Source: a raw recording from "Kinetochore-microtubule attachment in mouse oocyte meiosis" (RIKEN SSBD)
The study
The authors ask how the stability of attachments between kinetochores and spindle microtubules is controlled over time and space during meiosis I in oocytes, looking at Aurora B/C kinase, PP2A-B56 phosphatase and the stretching of bivalents (paired homologous chromosomes).

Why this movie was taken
It is one of many recordings of oocytes expressing mNeonGreen-Nsl1, PP2A-B56ε-mNeonGreen or PP2A-B56ε-mNeonGreen-Nsl1, made to compare these fusions. Nsl1 is a kinetochore protein, so joining B56ε to it is presumably meant to place the phosphatase subunit at kinetochores. Which fusion this oocyte had is not recorded. Left panel: confocal fluorescence, maximum projection of 17 planes 1.5 µm apart, so depth is lost; green is the fusion, magenta H2B-mCherry (chromosomes). Right panel: transmitted light, middle plane only. Field 30 µm, 0.068 µm per pixel. 90 frames, about 10 min apart, 0 to 891.7 min; the stage at the first frame is not recorded. Whole-field jumps are probably re-centring. Images are smoothed with fixed contrast per channel, bleaching is uncorrected, and a weak channel may show mostly background. Not chosen for its content, so it may be uneventful.

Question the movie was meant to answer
Where is the green fusion relative to the chromosomes over time, and how do the chromosomes behave in an oocyte expressing it?

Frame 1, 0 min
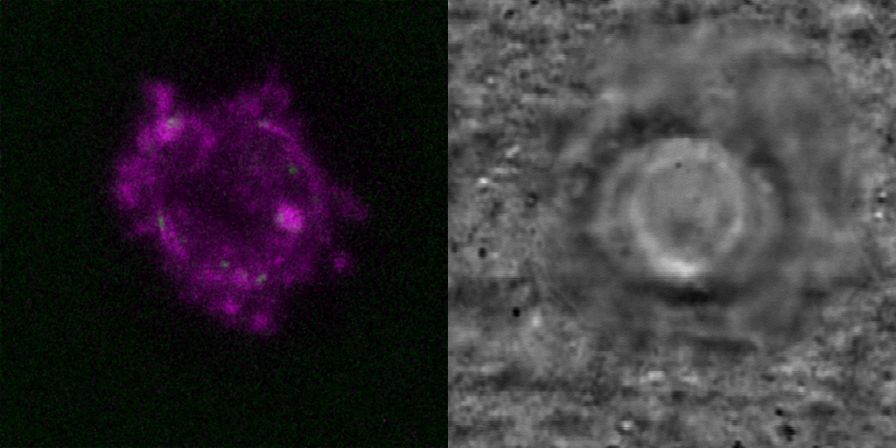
This is a mouse oocyte paused in prophase of meiosis I, with its nucleus (the germinal vesicle) apparently still intact. A smooth nuclear area stands out from granular cytoplasm in transmitted light, and the round body within it, 7 to 10 µm across, is the nucleolus. H2B-mCherry shows chromatin wrapped around a dark interior of matching size, with loose strands reaching outward and a few dense clumps, probably clustered pericentromeric heterochromatin. This perinucleolar wrapping is typical of fully grown oocytes ready to resume meiosis.

The fusion forms only a handful of faint foci, on the nucleolar rim and in or beside dense chromatin, where centromeres would be expected. That fits some loading at centromeres, but the signal is weak and cannot tell us which fusion is present.

Normally, germinal vesicle breakdown releases 20 condensing bivalents, microtubules build a spindle around them, and kinetochores capture its fibres. Aurora B/C destabilises attachments and PP2A-B56 opposes it, so early errors can be corrected and stretched, bioriented bivalents then held stably. Tethering B56ε to Nsl1 would presumably shift that balance toward stability, perhaps too early. The test is whether the fusion accumulates at kinetochores, and whether bivalents still align and separate.

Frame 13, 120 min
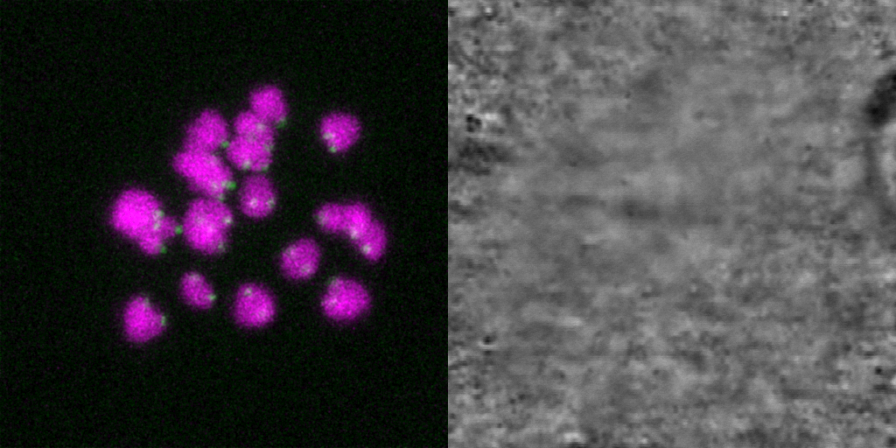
The oocyte has resumed meiosis and entered prometaphase I, presumably driven by rising CDK1 activity. The nucleus is still sharply bounded at 20 min. By 40 min its border and nucleolus are fading and a faint haze of fusion fills the nuclear region, probably soluble protein entering by import or through a leaky envelope. By 50 min the haze has largely gone and the nucleolus has almost disappeared, so germinal vesicle breakdown is essentially complete.

The chromatin meanwhile condenses and collapses from its perinucleolar shell into a mass about 10 to 12 µm wide, then resolves from about 70 min into compact bodies, most likely bivalents, though overlap in projection prevents counting all 20. They have since spread over about 18 µm, probably pushed apart by growing microtubules, which are unlabelled here.

The fusion now marks many discrete foci at chromosome edges, often paired, as expected for kinetochores. Kinetochore loading is therefore clearer, but Nsl1 or B56ε could each produce it. No metaphase plate has formed, which is normal this early and does not yet reveal an attachment defect.

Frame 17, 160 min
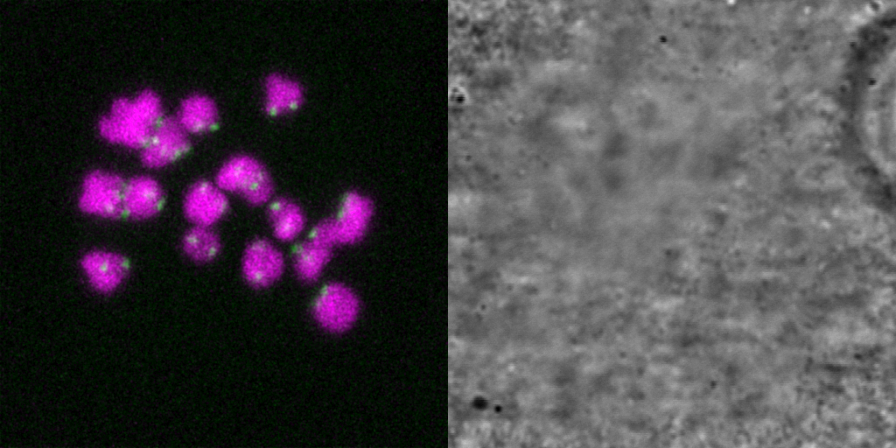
Prometaphase I continues, with the bivalents keeping their compact form and jostling without yet forming a plate. Neighbours shift by a few micrometres between frames. A crowded pair at one edge of the group resolves into two bodies by 160 min, while others at the opposite edge come together. The group still spans about 18 to 20 µm, so this is rearrangement rather than congression.

The orientation of outer bivalents is the clearest clue. Most carry their fusion foci on the side facing the group's centre, with chromatin outward; the isolated upper bivalent shows two inward foci, about 1.4 µm apart, at 150 and 160 min. Foci at opposite ends would suggest stretching and biorientation, but these bivalents lack that arrangement. In other mouse oocytes, early bivalents sit on the surface of a microtubule ball with kinetochores facing it, probably the case here, though microtubules are unlabelled.

The fusion remains at kinetochores without obvious strengthening. Alignment is still too early to judge.

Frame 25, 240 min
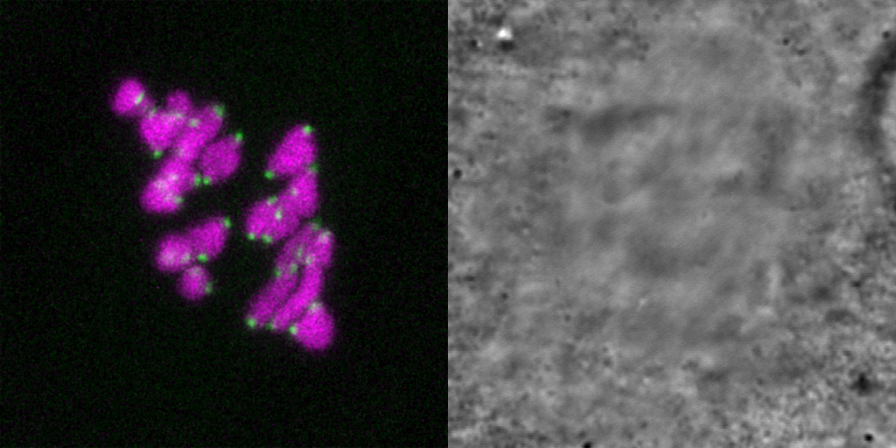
The bivalents are being reoriented and stretched along a common axis, which suggests the microtubules have moved from a ball to a bipolar spindle. Until about 190 min they mostly jostle as before. By 210 min they have gathered into two groups flanking a chromosome-poor gap. The clearest change comes by 230 min, when several become oval or rod-like with fusion foci at opposite ends. By 240 min many long axes run roughly parallel and foci on one upper bivalent lie about 4 µm apart, against 1.4 µm for the inward-facing pair measured earlier.

This pattern fits kinetochores of homologous chromosomes being pulled toward opposite poles while chiasmata hold them together. The hollow arrangement may be the prometaphase belt known from other mouse oocytes, seen obliquely. Some bivalents remain round with foci on one side, so they may be end-on or not yet bioriented.

The fusion stays at kinetochores as stretching begins, about three hours after nuclear breakdown, so it has not prevented apparent biorientation. A compact plate is still absent.

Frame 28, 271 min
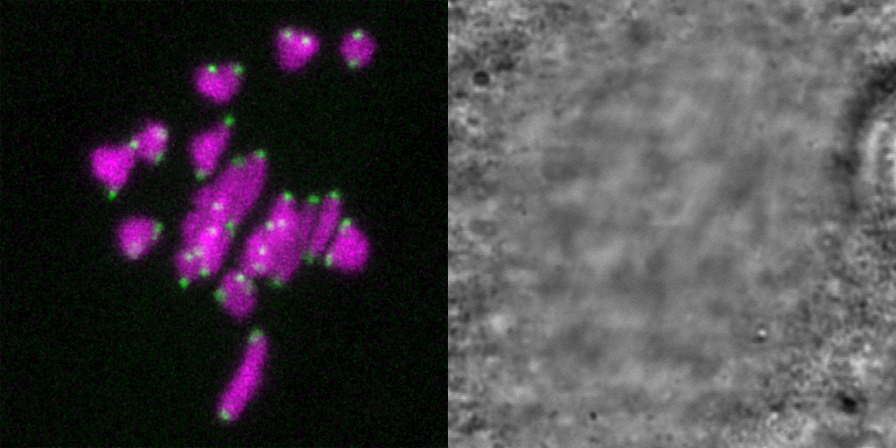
Bivalent behaviour is splitting into two classes: some congress and biorient while others drift off the equator. Centrally, the chromosome-poor gap narrows by 250 min and has largely closed by 260 min. By 271 min the stretched bivalents lie side by side, many with fusion foci at opposite ends, as if a rough plate is assembling across an oblique spindle axis.

Outside it, the group loosens and now spans about 27 µm. One rod moves away along that axis between 260 and 271 min yet remains stretched, its terminal foci nearly 6 µm apart, so tension alone has not kept it at the equator. Two bivalents appear far toward the opposite side at 260 min, having moved rapidly or entered the imaged volume. Several outliers carry both foci on one side. In some the pair lines up with the rods' axis while chromatin bulges outward, which fits biorientation at the spindle surface; in others it lies across that axis, so these may be mono-oriented or laterally attached.

Prematurely stabilised attachments could cause this, but so could ordinary unfinished error correction. The fusion remains at kinetochores, and no homologues have clearly separated.

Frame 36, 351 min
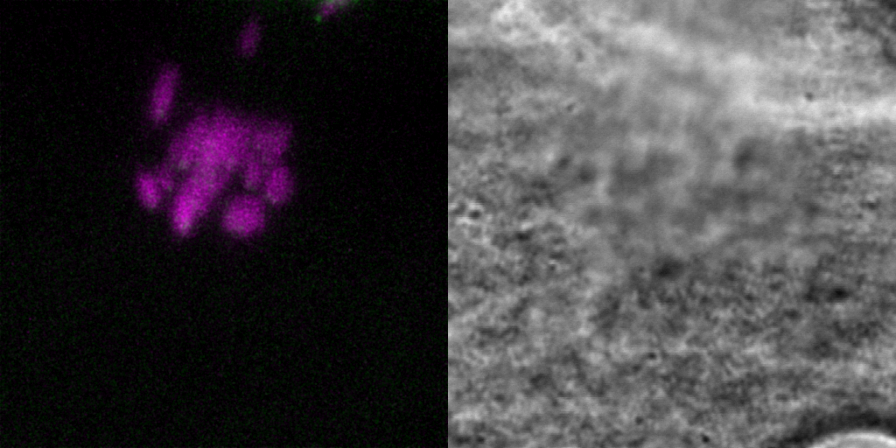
Anaphase I begins, most likely between 331 and 341 min and nearly five hours after nuclear breakdown, from a plate that never became compact. Until 331 min most bivalents remain under bipolar tension, lying roughly parallel with fusion foci at opposite ends. Several stay off the equator. The outlying rod bends at 301 min, then straightens by 311 min with terminal foci about 5.6 µm apart, so its chiasmata are probably still holding. Another outlier at 321 and 331 min carries foci only at its poleward end and may be mono-oriented.

By 341 min the rods have given way to smaller bodies, most with foci at the end facing away from a new patchy band of fusion about 13 µm wide. Chromatin area in view falls by about a third, as expected if the partner set has moved out of the field. Leading kinetochores and a band behind them fit homologues moving poleward from a central spindle; another oocyte of this set forms such a band between two separating sets. A few bodies lie in or beside the band and may be lagging. PP2A-B56 acts with KIF4A at the anaphase central spindle in other cells (PMC7108865), so the band may reflect the B56ε part, if present.

At 351 min the chromatin is dim and blurred and its foci are lost, probably through depth or defocus, so fusion release cannot be claimed.

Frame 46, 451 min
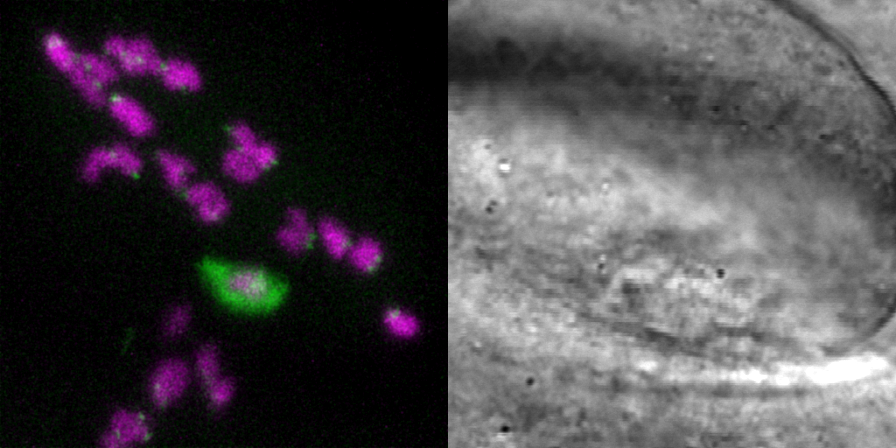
Anaphase I leads into an untidy division. By 361 min the fusion band has condensed into a bright body about 5 by 4 µm, probably the compressed spindle midzone; in another oocyte of this set the same kind of body forms between the separated homologues as the cell cleaves. H2B signal lies within it, and from 371 to 381 min a thin line of chromatin reaches from it toward the main mass, so some chromosomes probably lag or bridge across the cleavage plane.

That mass, about 10 µm wide and blurred by depth until 401 min, is probably one homologue set; it opens into a curved file by 421 min. At 431 min the view shifts and a second, crowded set appears on the other side of the bright body, while a curved boundary is visible in the cytoplasm. This fits division into oocyte and polar body, though the single transmitted plane cannot show the whole furrow.

By 451 min the second set has loosened into compact bodies, mostly 2 to 3 µm long, scattered over more than 25 µm, while only part of the first set remains in view. The scatter is therefore mainly one set dispersing after anaphase. Most bodies lack the opposite-ended foci of stretched bivalents, as expected of separated homologues, but chromosomes cannot be counted. Fusion foci are visible again on sharply imaged chromosomes, so their earlier loss was probably defocus.

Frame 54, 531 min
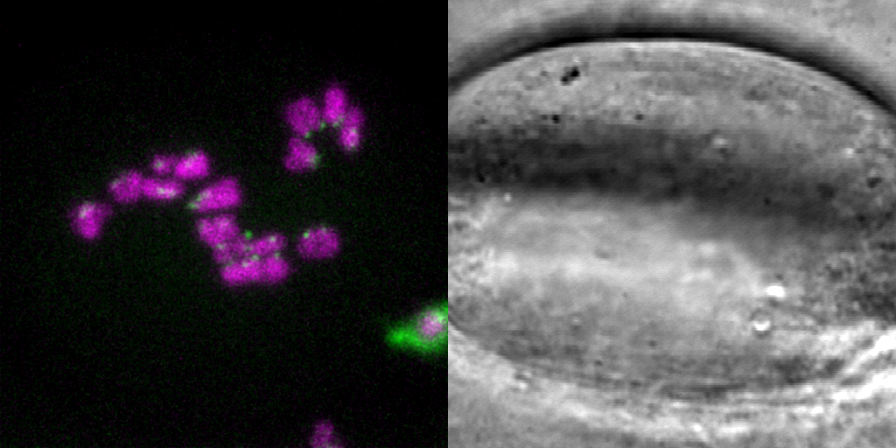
The oocyte has probably divided, but the chromosomes in one of the products are not settling into a stable second spindle. A smooth lens-shaped lobe, about 24 µm deep and wider than the field by 531 min, is set off from neighbouring cytoplasm by a lasting border, so an oversized polar body or near-equal cleavage now seems likelier than a cytoplasmic fold. The set on the other side of this border mostly leaves view, so its arrangement cannot be followed here.

In the lobe, chromosomes cluster at 461 min, lie roughly parallel by 491 min, form rows at 501 min and become a chain by 531 min. Such reshuffling suggests active but poorly organised microtubules. Four separate bodies turn their foci inward at 531 min, perhaps around a small aster. Chromatin stays condensed, as expected when oocytes pass to meiosis II without interphase.

The fusion persists at kinetochores. Its brightest body, about 5 to 6 µm long with H2B signal inside, stays at the outer end of the border, where a remnant of the spindle midzone with trapped chromatin would be left as the furrow closed.

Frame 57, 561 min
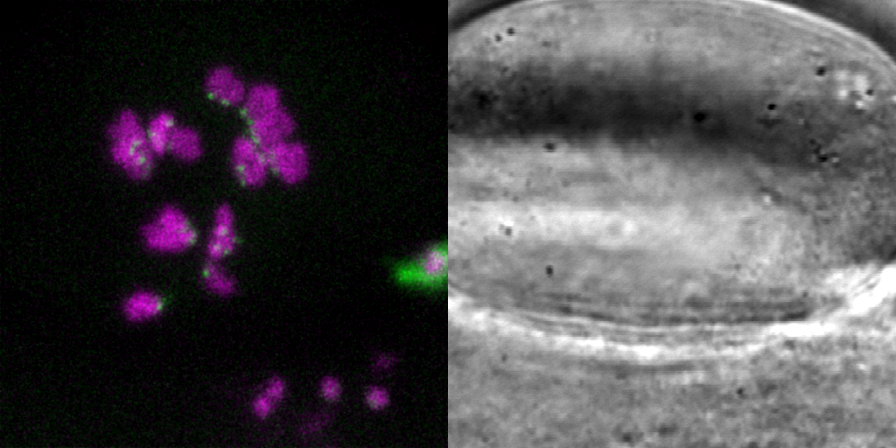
The lobe's chromosomes still form no second meiotic plate; they stay condensed and keep regrouping around what may be a shared microtubule focus. The chain loosens at 541 min into separate rods, many with fusion foci near one end and facing a chromosome-poor space, which a right-hand cluster faces from the opposite side. A chain is seen again at 551 min, then by 561 min clusters and single bodies ring an open centre about 15 µm across, many foci turned inward. Mouse chromosomes are telocentric, so one-ended foci fit separated homologues whose sisters remain joined. The arrangement recalls early prometaphase and suggests an aster or disordered ball rather than a bipolar spindle, though rotation in projection could contribute and individuals cannot be tracked.

The lobe's rounded end, in view at 541 min, and several smaller chromatin bodies reappearing beyond its border at 561 min strengthen the case for partition into two cells. Most of that other set is still out of view, so its arrangement is unknown. The bright body, with its H2B core, lies in the cleft where the two cells meet, as expected for a midzone remnant holding trapped chromatin. Kinetochore fusion persists without clear change.

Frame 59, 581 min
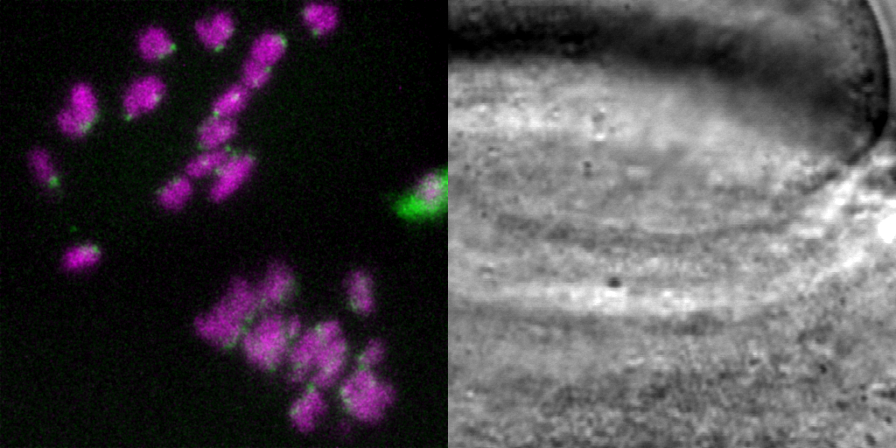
Both partner cells now appear to hold substantial sets of condensed chromosomes, and neither has formed a compact meiosis II plate. In the lobe, the clusters separate by 571 min into mostly discrete bodies around an open centre. By 581 min they have spread from about 16 to 23 µm, with an arc of single chromosomes facing an oblique row. Most arc chromosomes keep their fusion foci toward the space between, which again fits kinetochores held by a shared but weakly organised microtubule array. The loose row could be a partial attempt at alignment, but its foci show no consistent opposite-ended pattern.

Beyond the border, a crowded group about 14 µm long comes into view, each part carrying fusion foci. The bright cleft body shifts about 4 µm the same way, so this is largely sample drift or re-centring, not chromosome migration. These are therefore not just the few small bodies seen at 561 min: the partition looks substantial on both sides, though overlap prevents a count or proof of equal segregation.

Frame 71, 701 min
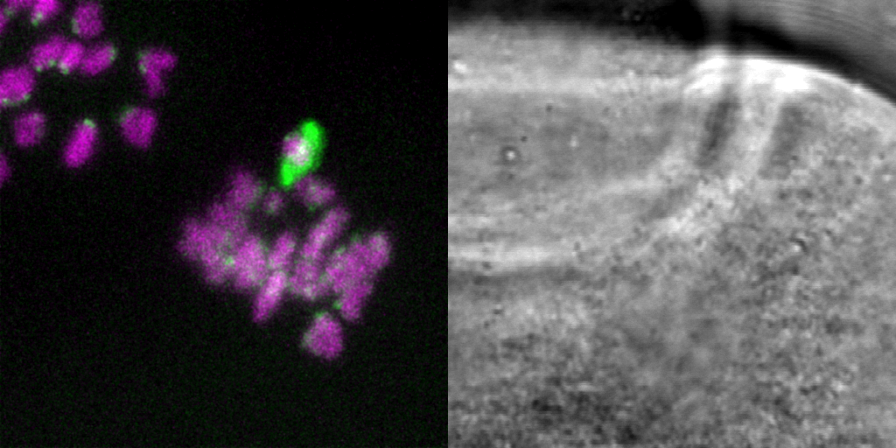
The two cells now differ in how well they organise their chromosomes, though neither shows separation. Beyond the border, the crowded set forms an oblique row about 14 to 16 µm long by 601 min. Several rods lie side by side across it, and the arrangement largely persists while single chromosomes remain off both faces. This looks like a rough, thick meiosis II plate, so a partly bipolar spindle is plausible. Some rods reach 4 to 5 µm, however, and overlap leaves open whether they are dyads or unseparated homologues.

In the lobe, chromosomes keep regrouping: clumps at 621 min give way to loose rows by 661 min and to a ring with many inward-facing fusion foci by 701 min. This again suggests microtubules without stable poles.

The lobe's shift out of view is mostly drift. The lower set also nears the bright cleft body as the border steepens, so the pair probably rotates. Kinetochore fusion persists without clear change.

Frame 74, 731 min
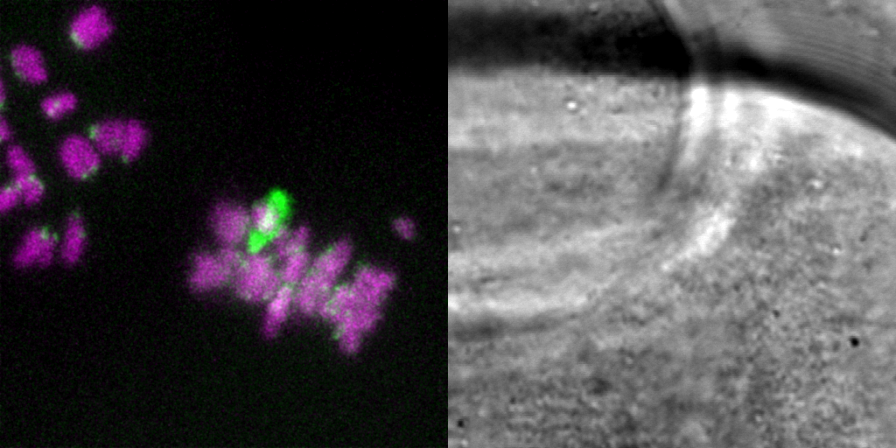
The set beyond the border is strengthening its rough plate, which suggests that its spindle is becoming better organised and chromosomes are still congressing. At 701 min one round chromosome lay off the face away from the cleft; from 711 min it is continuous with the row's end. By 731 min several bodies on the opposite face have also drawn in, leaving side-by-side rods in a tighter row about 15 µm long. Overlap could account for part of this. A small chromosome lies just off the other corner at 711 min and about 4 µm away by 721 min, then stays there, so capture remains incomplete or unstable. Kinetochore foci in the row are too crowded to show whether sisters are bioriented, and nothing separates.

The lobe's chromosomes regroup from a ring into clumps, then scatter over at least 15 µm without a common axis, so its microtubules still appear to lack stable poles.

The bright cleft body comes to overlap the plate, moving about 4 µm relative to it, probably through continued rotation of the pair. Kinetochore fusion persists.

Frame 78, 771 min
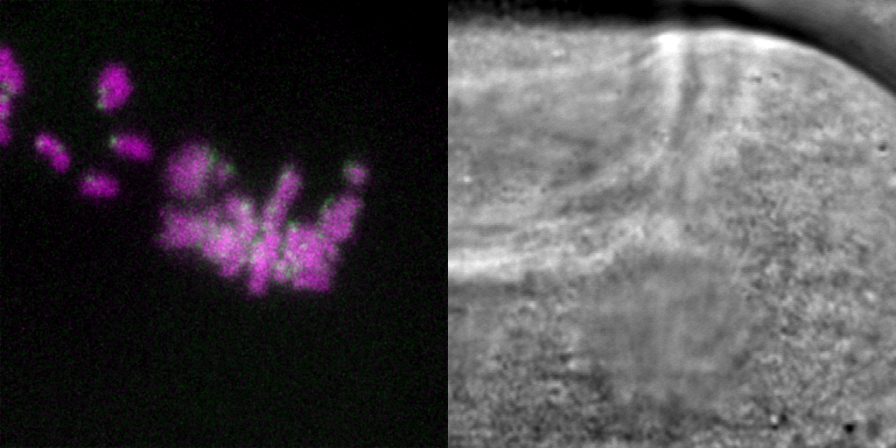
The set beyond the border keeps its rough plate, and a possible outline of its spindle now appears. From about 761 min a smooth, granule-poor zone 10 to 12 µm across emerges in transmitted light, under the plate and extending beyond its face away from the border. Spindles exclude organelles in oocytes, so this may be one spindle half, although microtubules are unlabelled and rotation could simply have brought it into the middle plane.

Alignment does not improve further. The row still spans about 13 to 14 µm, but by 771 min it bows into a cup, with rods projecting toward the border. The small outlier stays about 4 µm away until 761 min, then almost meets the arm rising from the row, through capture or overlap.

The bright cleft body dims from 751 min and is gone by 771 min. Kinetochore foci remain, so bleaching is not the reason; it rotated out of the imaged volume or, if it is a midzone remnant, broke down.

The lobe's chromosomes form another ring by 761 min, then scatter, still without stable poles. Neither set visibly separates.

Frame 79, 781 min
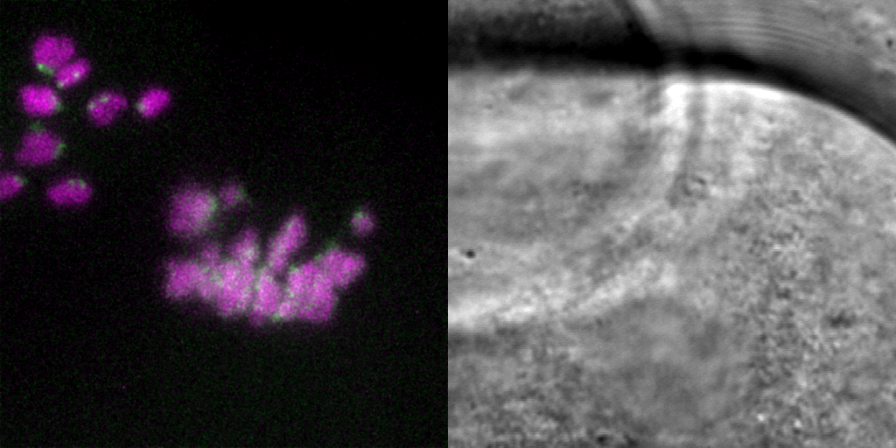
The set beyond the border holds its rough plate and becomes slightly flatter, which suggests its spindle is maintaining alignment without yet completing it. Most of its roughly 3 µm displacement is shared with the cell surface, so it is drift. Relative to the row, the arm that had bowed toward the border folds down, while the full width stays near 13 µm. The longest projecting rod, about 8 µm at 771 min, now looks like two shorter bodies, so it was probably end-to-end overlap. The small outlier stays apart as the arm falls away, so its near-contact was not a lasting capture. The granule-poor zone moves with the plate, supporting a real structure such as a spindle half.

In the lobe, at least eight bodies are in view, scattered over about 11 µm and farther from the plate. They share no common axis, again fitting unstable poles, although rotation could have exposed some of them. Kinetochore foci persist, and neither set separates.

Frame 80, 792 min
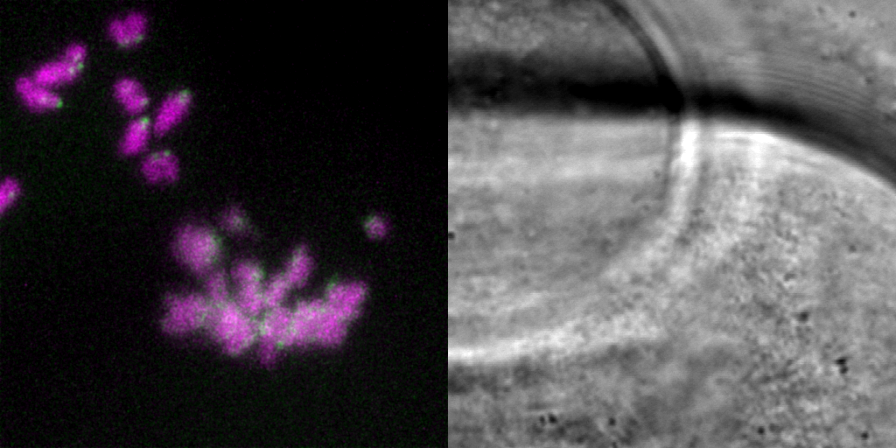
The set beyond the border still has no stable metaphase, and its rough plate is loosening slightly on the face toward the lobe. The row keeps its 14 µm width, but by 792 min several rods stand out from it as separate projections. They could be chromosomes slipping out of alignment, or a tilted plate seen more obliquely. The small outlier fails to join: while the row shifts about 2 µm deeper, it stays nearly in place, so its gap from the row's end widens to about 5 µm. This fits weak or lost spindle attachment, though rotation could contribute.

The lobe's border becomes a crisp, continuous curve, strengthening the case for complete partition. The granule-poor zone fades at the same time, probably because the middle plane now cuts elsewhere, so it remains only a tentative spindle outline.

In the lobe, scattered chromosomes regroup into a crowded trio and a loose foursome, still without a shared axis. Kinetochore fusion persists, and neither set visibly separates.

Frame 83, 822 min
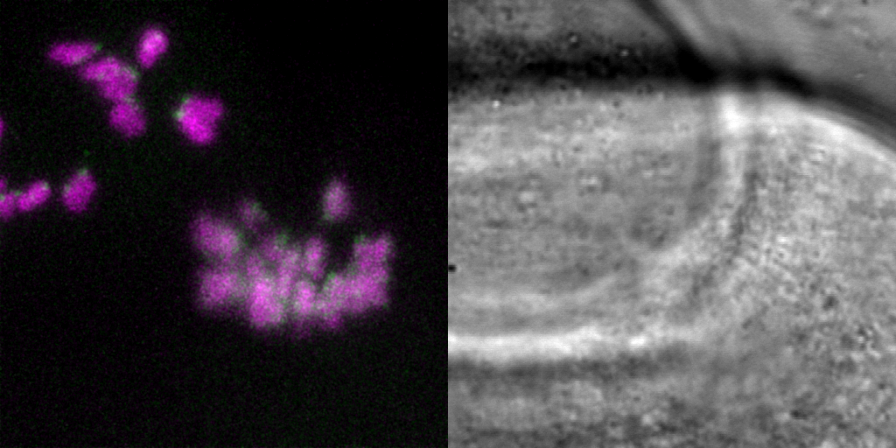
The set beyond the border still cannot hold a stable metaphase: the row persists while one chromosome leaves it. The rod that projected from the lobe-facing side by 792 min stays connected at 802 min, separates by 812 min, and by 822 min lies about 2 µm farther from the row. Its visible fusion focus faces back toward the plate, so that kinetochore does not lead the movement, as expected in simple poleward pulling. Weak attachment or pushing on its arms is more likely, though tilt could exaggerate the gap. The row keeps its 13 µm width but looks thick, with bodies stacked at both ends. The earlier outlier fades at 802 min and is gone by 812 min, probably out of the imaged volume rather than captured.

The lobe's chromosomes keep regrouping, from a central cluster at 802 min into dispersed bodies and then three separate groups, still without an axis. Border and row shift together by about 2 µm, which is drift. Kinetochore fusion remains, and no anaphase is visible.

